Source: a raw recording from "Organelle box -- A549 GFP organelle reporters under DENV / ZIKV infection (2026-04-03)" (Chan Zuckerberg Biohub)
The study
Live A549 human lung adenocarcinoma cells, each well carrying one GFP-tagged organelle marker, were imaged in 3D every 6 h on a spinning-disk confocal in two uninfected wells, one dengue-infected well and one Zika-infected well. The collection allows organelle markers and cell appearance to be compared across these conditions over time.

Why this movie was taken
It is one of 17 uninfected control fields for this marker (wells A6 and B6); this one is from well A6. Left panel: GFP-tagged MAP1LC3B, a marker for autophagosomes, as a maximum projection that may not span the cells' whole depth, shown with gamma 0.7; the brightest parts can saturate. Right panel: label-free phase of the same field, one plane. Scale 0.352 µm per pixel. There are only 4 frames, at 0, 6, 12 and 18 h after the first; filming began a few hours after virus was added to the infected wells. Cells can move, divide or detach unseen between frames. Bleaching, drift and focus were not corrected. Fields of one well may overlap and are not independent replicates. The field was not chosen for what it shows.

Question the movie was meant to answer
Without virus, how do the MAP1LC3B signal and the cells' shape, number and arrangement compare across the four time points, as a baseline for the infected wells?

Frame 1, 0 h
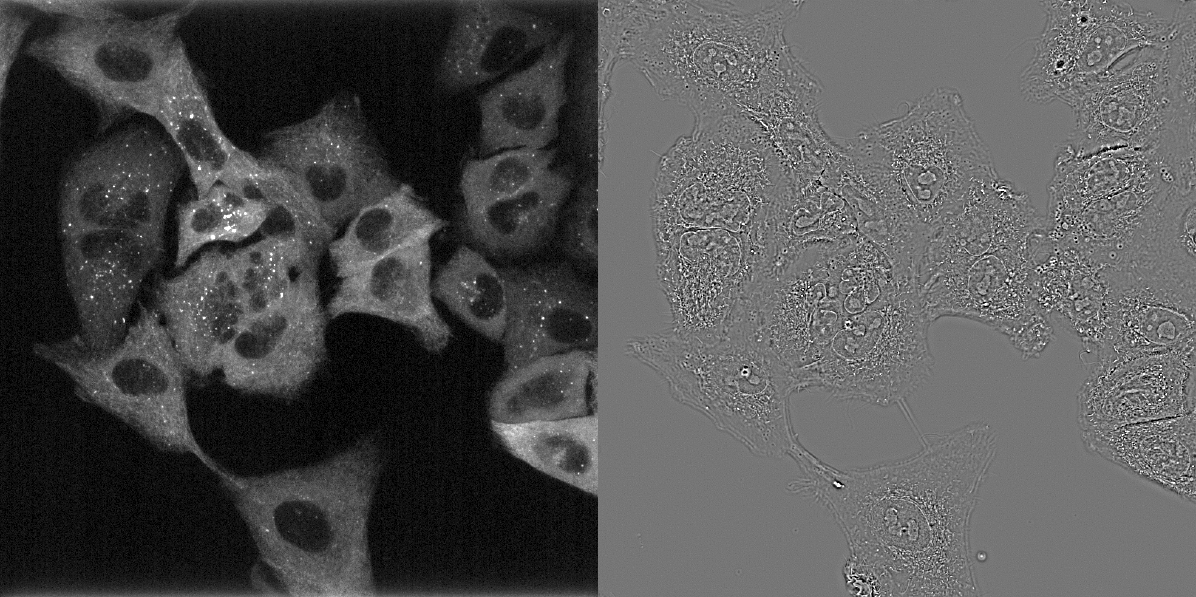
These A549 lung carcinoma cells carry GFP-tagged MAP1LC3B, which reports autophagy, the pathway that wraps cytoplasm in double membranes and delivers it to lysosomes. In general, unlipidated LC3B is diffuse in the cytosol, and its lipid-conjugated form concentrates on autophagosomes as puncta. Puncta therefore reflect a balance between formation and lysosomal clearance; their number alone does not measure flux, and some may be protein aggregates. Dengue and Zika are known to engage this pathway, so this uninfected field provides a baseline.

At the start, most reporter is cytosolic and the nuclei are comparatively dark, so only a small share sits in puncta, consistent with basal autophagy. That activity is uneven: some cells hold many puncta, while the large cell at the bottom has few. In several cells puncta gather beside the nucleus, one group lying in a nucleus's indentation, probably where autophagosomes meet lysosomes near the centrosome. Diffuse brightness also differs between neighbours, probably through unequal expression or cell thickness.

The culture is subconfluent, with flattened, spread cells in contacting groups around open substrate, and thin processes bridging part of the gap. The central cell appears to hold several nuclei or lobes, perhaps from failed cytokinesis, although overlapping cells could look similar. No rounded mitotic cell is evident.

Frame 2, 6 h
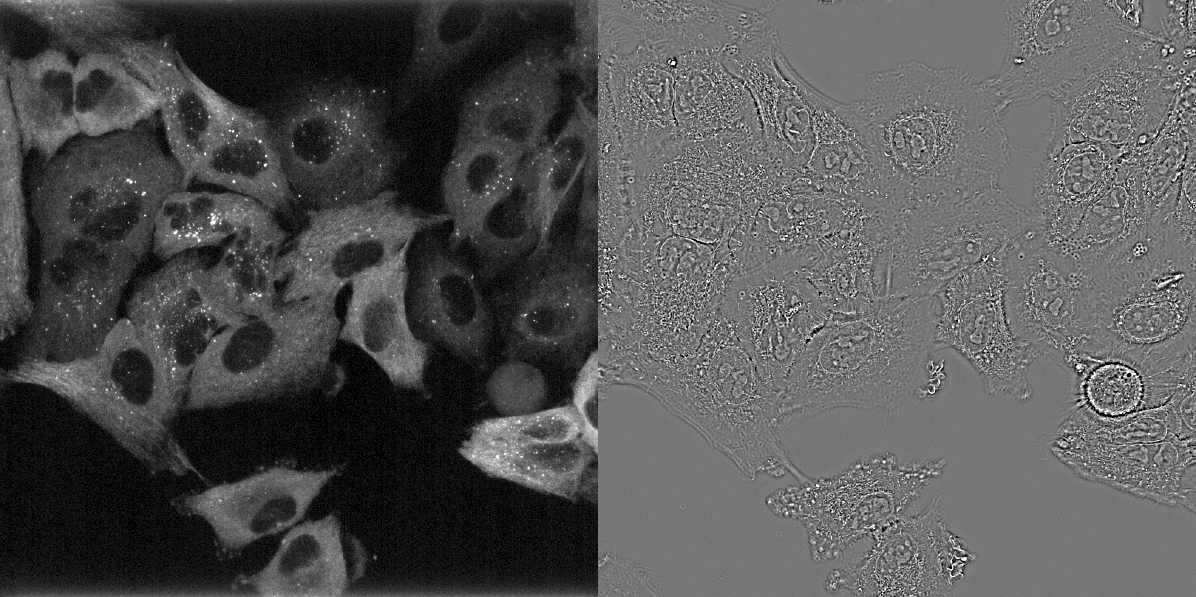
The uninfected culture keeps basal autophagy while its cells migrate, spread and probably divide. Most LC3B stays cytosolic, and puncta remain unequal between cells: the small cell with the brightest puncta still holds a cluster beside its lobed nuclei, while some neighbours have few. There is no field-wide shift toward puncta, although unchanged abundance does not establish unchanged flux.

One cell at the right has rounded up with radiating retraction fibres, and its LC3B is diffuse with no dark nucleus. This fits mitosis, when nuclear envelope breakdown lets cytosolic protein mix through the cell, though chromosomes are unmarked and early death could also cause rounding. Two smaller cells now occupy roughly where the large bottom cell lay, and a pair with facing nuclei has appeared at the upper left; both may be daughters, but immigration is possible.

The central "multinucleate" cell was at least partly several cells packed together: borders now separate a smooth, oval-nucleus cell from neighbours that still have lobed or fragmented nuclei.

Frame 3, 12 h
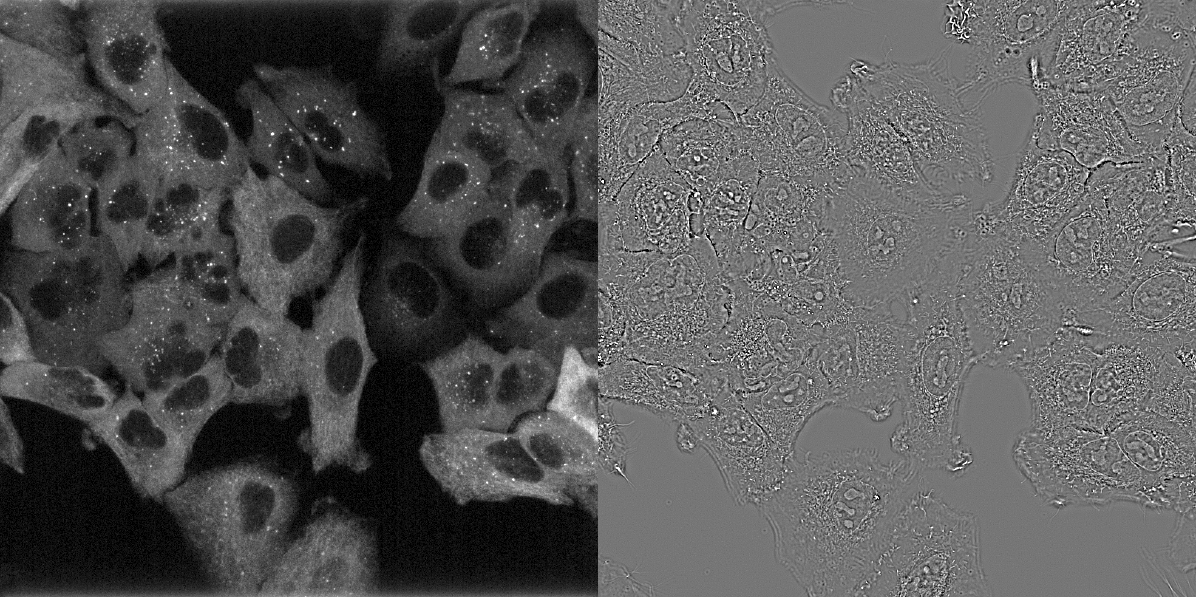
The culture is proliferating, and the rounded cell probably completed mitosis. Two flattened, similarly dim cells with adjacent nuclei now occupy its site, making early death less likely. Their nuclei again exclude most LC3B, as expected once nuclear envelopes re-form, and puncta lie around or over them, so autophagic structures are visible again after the diffuse rounded stage. The dim cell at the upper centre has likewise been replaced by two neighbouring cells, and the single spread cell at the lower left edge of the main group by two that share a straight border; both pairs are probably daughters of unseen divisions.

The cells are more crowded on both sides, through division and probably some immigration. The two lower cells have spread into broad, thin sheets, one now reaching the main group, while the bright central cell has elongated, consistent with migration under adhesion and tension.

Basal autophagy remains uneven. A cell with lobed nuclei still holds a cluster of puncta where the brightest one lay, and is probably the same cell. Its cluster and its diffuse LC3B are both dimmer and the cell looks broader, so thinning by spreading or reporter dilution could account for some of the loss, as could lysosomal clearance. Modest puncta persist across many cells, and lobed nuclei recur, without a field-wide autophagic shift.

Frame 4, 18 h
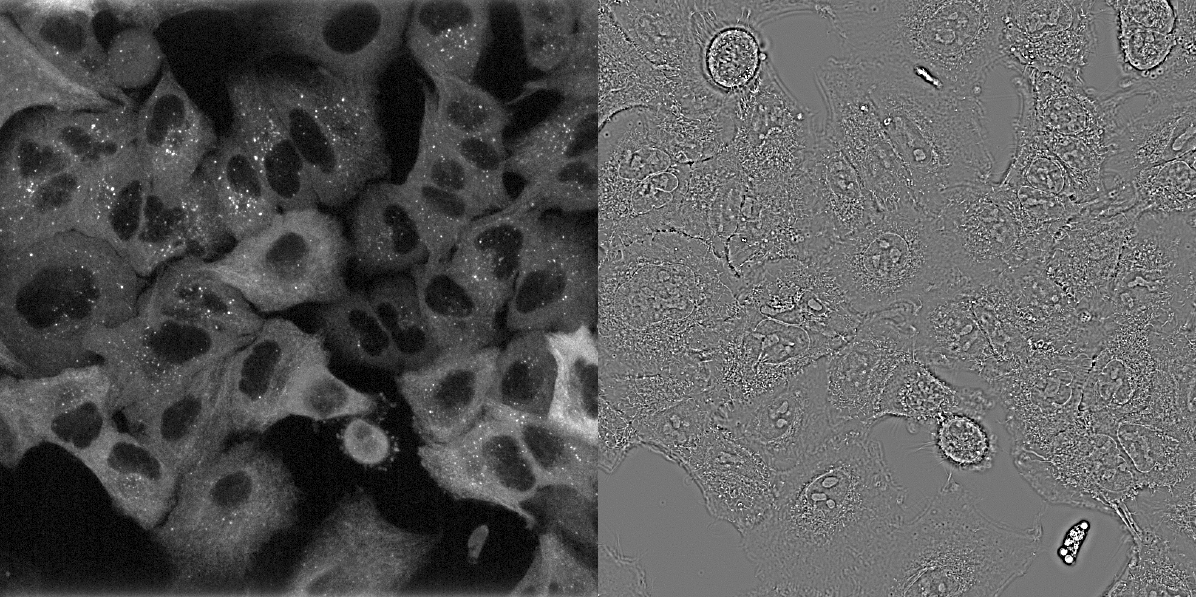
The uninfected culture continues to proliferate and fill its substrate. The dim cell between the central and right groups has been replaced by two bordering cells, probably its daughters, and the groups now nearly meet. Two single cells have clearly rounded up, one at the upper left and one beside the lower gap, both with mostly diffuse LC3B. Mitotic rounding fits the upper one best. The lower one, ringed by retraction fibres or small blebs, retains an off-centre darker patch, so division, detachment or early death all remain possible. At the upper right edge two raised, rounded bodies are pressed together, each with a small LC3B-poor patch. They are probably sister cells that have just divided and are re-forming nuclei, although two separate rounded cells could look alike.

The elongated cell has lost its spread shape. It may have become the compact cell beside the lower rounded one, the rounded cell itself, or the parent of both. A refractile, vesicle-filled, weakly fluorescent body in open space is probably a dying cell or its remnant.

Bright puncta are prominent in several upper cells, yet bordering cells stay largely diffuse. The uninfected baseline is therefore uneven basal autophagy amid growth, rounding and occasional probable death; flux remains unmeasured.

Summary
Autophagy wraps cytoplasm in membranes and delivers it to lysosomes. In general, LC3B is diffuse until lipid conjugation concentrates it on autophagosomes as puncta. In these uninfected A549 cells most reporter stayed cytosolic from 0 to 18 h and a small, unequal share sat in puncta, consistent with basal autophagy.

Meanwhile the culture grew. At 0 h, spread cells formed separated groups. By 6 h, two smaller cells occupied the large lower cell's place and another cell had rounded with diffuse LC3B and no dark nucleus, probably in mitosis. By 12 h two flattened cells with LC3B-poor nuclei and puncta held its site, as expected after division, and the dim upper cell and the lower-left spread cell had each become a pair. By 18 h another dim cell had been replaced by two, the groups nearly met, and two more single cells had rounded, the lower one with unknown fate; a touching rounded pair at the edge had probably just divided. A refractile body was probably a dying cell or remnant. Immigration may also have added cells.

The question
Partly. All four frames show LC3B mainly cytosolic, with no sustained field-wide shift: detected bright puncta stay at about 15 to 17 per 1000 µm² of cell area. They remain unevenly shared. The brightest cluster, clear at 0 and 6 h, is probably still there but dimmer at 12 h, and several upper cells are strongly punctate at 18 h. Cells with a visible nucleus or rounded body, counted by eye, rise from about 24 to 27, 37 and 45, while the share of the field covered by cells grows from roughly 56% to 83%. Most remain flattened; clear rounding appears at 6 and 18 h.

This is a baseline of growth and uneven autophagosome abundance. One field cannot define well-to-well variation, and six-hour gaps hide lineages. Bleaching, focus and incomplete depth limit intensity and puncta comparisons, and flux is unmeasured.

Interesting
1. Lobed or fragmented nuclei recur, some beside abundant puncta (0, 6 and 12 h). Failed division or missegregation could raise autophagy, but cell thickness or overlap could mislead. The nuclear shapes are fairly secure; the link is a guess. A DNA and membrane stain, with puncta scored against nuclear shape, would test it.

2. The rounded cell at 6 h shows no distinct puncta, whereas its probable daughters at 12 h have them; the upper rounded cell at 18 h keeps a few. In other work autophagosome synthesis is repressed during mitosis, but LC3 puncta can outlast it by about 30 min and are a poor readout there [PMC7138195]. Rounding can also blur puncta or move them out of the sampled depth, so confidence is low. Minute-scale, full-depth imaging of a chromosome marker with early markers such as ATG13 or WIPI2 would help.

3. Probable sisters have similar diffuse brightness while other neighbours differ strongly (12 and 18 h). Daughters may inherit similar reporter levels, so expression could bias punctum detection. Confidence is moderate for similarity and low for heritability. Lineage tracking, with an independent cytosolic reference and endogenous LC3 staining, would separate expression from autophagy.

